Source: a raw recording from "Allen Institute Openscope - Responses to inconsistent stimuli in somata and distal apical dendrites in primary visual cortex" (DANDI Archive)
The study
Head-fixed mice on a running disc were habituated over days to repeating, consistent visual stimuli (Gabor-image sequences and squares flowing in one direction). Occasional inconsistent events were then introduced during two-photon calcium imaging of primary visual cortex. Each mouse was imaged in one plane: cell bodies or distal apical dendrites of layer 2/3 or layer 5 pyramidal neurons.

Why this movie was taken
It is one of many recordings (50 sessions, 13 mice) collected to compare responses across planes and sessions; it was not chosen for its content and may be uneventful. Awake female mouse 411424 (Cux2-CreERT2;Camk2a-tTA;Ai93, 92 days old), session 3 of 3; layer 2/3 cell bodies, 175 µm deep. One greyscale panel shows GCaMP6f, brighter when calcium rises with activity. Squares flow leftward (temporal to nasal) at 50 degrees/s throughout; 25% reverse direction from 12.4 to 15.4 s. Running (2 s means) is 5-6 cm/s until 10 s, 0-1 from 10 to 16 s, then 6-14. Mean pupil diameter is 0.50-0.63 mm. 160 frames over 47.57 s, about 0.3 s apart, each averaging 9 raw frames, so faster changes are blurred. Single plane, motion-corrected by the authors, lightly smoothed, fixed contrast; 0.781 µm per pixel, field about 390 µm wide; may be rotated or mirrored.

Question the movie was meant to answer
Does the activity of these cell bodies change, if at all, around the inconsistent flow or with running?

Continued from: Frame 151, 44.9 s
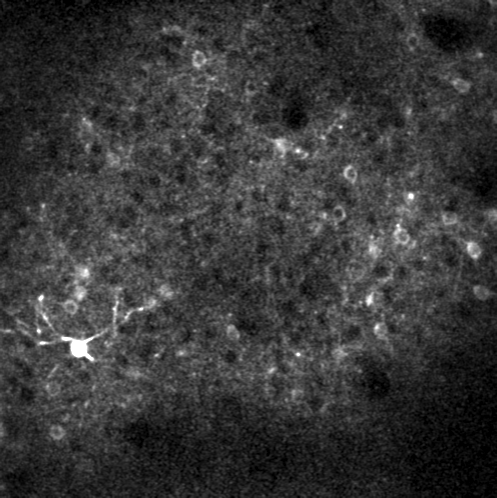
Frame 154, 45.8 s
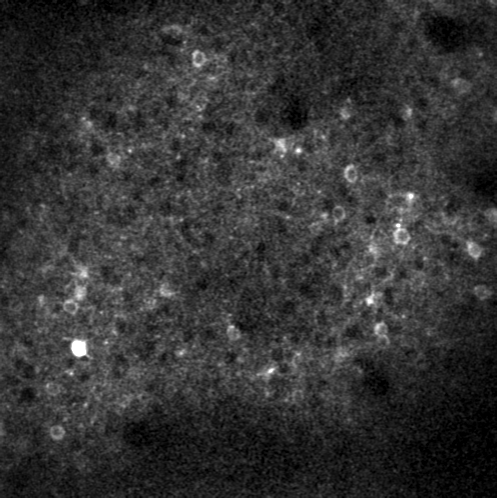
The repeatedly bursting layer 2/3 neuron loses its dendritic calcium in two stages, so it probably kept spiking at a lower rate after 44.9 s and then stopped. The outlying branches fall to about 60-70% of their rise by 45.2 s and 40-60% by 45.5 s, while the thick proximal stumps hold better; by 45.8 s both have dropped close to baseline in a single step. The collapse after 42.5 s was quicker, as expected if that burst ended at once. Fine processes have more membrane for their volume, so pumps probably empty them sooner, but the stumps were near saturation, which would also delay their visible fading. The soma remains saturated, so its own decline is hidden.

The neighbouring ring and mottled somata hold, making a depth shift an unlikely cause. Both lateral-edge neurons have returned to their resting brightness; the first simply rests brighter than its partner, which is a faint ring.

A short process, the spindle seen at 44.3 s, brightens again near the lower vascular patch at 45.8 s, and a lateral ring sharpens, but a single frame cannot separate activity from movement. Flow is unchanged and recruitment of somata stays sparse.

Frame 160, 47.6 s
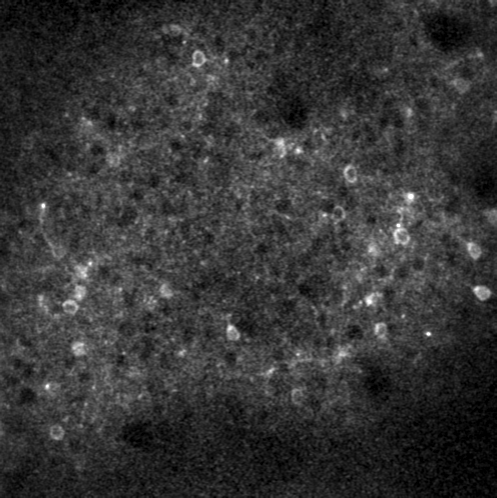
Layer 2/3 neurons again fire in turn, with consistent flow and running giving no joint activation in these two seconds. The compact lateral source brightens with radiating processes at 46.1 s, saturates most fully at 46.4 s and is near its earlier level by 47.0 s. It is the soma beside the lateral cluster that also burst at 4.8 s and during the reversal, with back-propagating spikes loading its dendrites, so it too fires with or without reversed flow.

The second lateral-edge neuron rises slightly at 46.7 s, then saturates at 47.0 s with a bright proximal dendrite. By 47.3 s the dendrite has faded and the soma's darker centre re-emerges. Its partner shows only a small rise at 46.4 s and is at rest by 47.0 s, so the pair need not burst together; the second neuron had already fired without it at 0.9, 26.9 and 28.4 s. This weakens the case for a consistent shared drive at 43.4 s. A steady ring also brightens briefly at 47.0 s, its nucleus still dark.

The repeatedly bursting neuron declines to a mottled disc. At 47.6 s a soma near the lower vascular patch brightens and a neurite ending in a punctum appears; activity or movement could explain these. No visible soma has fired only in the reversal, and one trial cannot exclude a graded response.

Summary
Layer 2/3 pyramidal neurons integrate feedforward, recurrent and modulatory input. Spikes admit calcium, which GCaMP6f reports with a decay of several hundred milliseconds. In this movie a few somata burst individually while most visible ones changed little. One soma, saturated at 0.0–1.2 s, burst weakly at 8.1 s and strongly from 20.3 s, including at 25.1, 31.4, 32.3, 33.5, 37.4, 38.6, 41.6–43.4 and 44.6–46 s. Its strongest bursts lit dendrites out to 60–80 µm, probably through back-propagating spikes. Others fired briefly: a soma beside a vascular patch at 6.6 and 40.4 s, one beside the lateral cluster at 4.8, 14.4 and 46.4 s, steady rings at 18.3 and 29.6 s, several cells at 32.0–32.9 s, and an edge pair at 43.4 s. Fine processes and neuropil behaved differently. They rose across the field from 13.8 s, peaked at 18.0–18.5 s, and flared again at 20.6 and 42.2–42.5 s. Steady rings did not dim then, so movement is unlikely to be the main cause.

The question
The movie answers partly. Activity does change, but the cause cannot be assigned. For 1.3 s after the reversal little happened. From 13.8 to 15.3 s active spots outside the most active cell's surroundings rose from about one to six per frame, and the neuropil brightened by about 5%, while the mouse was almost still. The strongest soma then had also burst at 4.8 s. The neuropil rose further, to about 15% above its earlier level, as running and a wider pupil returned after 16 s, then partly subsided, resembling the brief V1 depolarisation reported at running onset [PMC5883328]. Stopping at 10 s did not visibly quiet the cells, and activity was higher in the second, faster bout than in the first. The late-reversal rise could be a delayed mismatch response, a change in arousal before running, or chance. Three excerpts from stationary mice, one from this animal, showed no rise in active spots during the reversal beyond their usual fluctuations. One from a running mouse did, but that mouse slowed about then. Repeated trials matched for running are needed.

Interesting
1. One neuron dominates the strong events, bursting at irregular intervals of about 1–6 s after 20 s. It could be unusually excitable or strongly driven. Aberrant events caused by expression are known in related lines, but were found in only one of seven mice of this genotype [PMC5604087] and involve many cells at once, unlike this. I am confident of the recurrence, not the cause. Its rate could be compared across the session with running, pupil and stimulus, then checked by targeted patch recording.

2. Neuropil and fine processes rise together when few visible somata do. They may report input axons, dendrites of cells outside the plane, or single spikes too small to see in somata: single spikes are often missed in this line [PMC8060029]. I am moderately confident of the rise and not of its source. Averaging neuropil around many reversals and running onsets, with axonal imaging, would test this.

3. Two edge neurons about 35 µm apart burst together at 43.4 s, but one fired without the other at 0.9, 26.9, 28.4 and 47.0 s. Steady shared drive is therefore unlikely; I have low confidence from one coincidence. Spike-inferred correlations against shuffled data would test it.

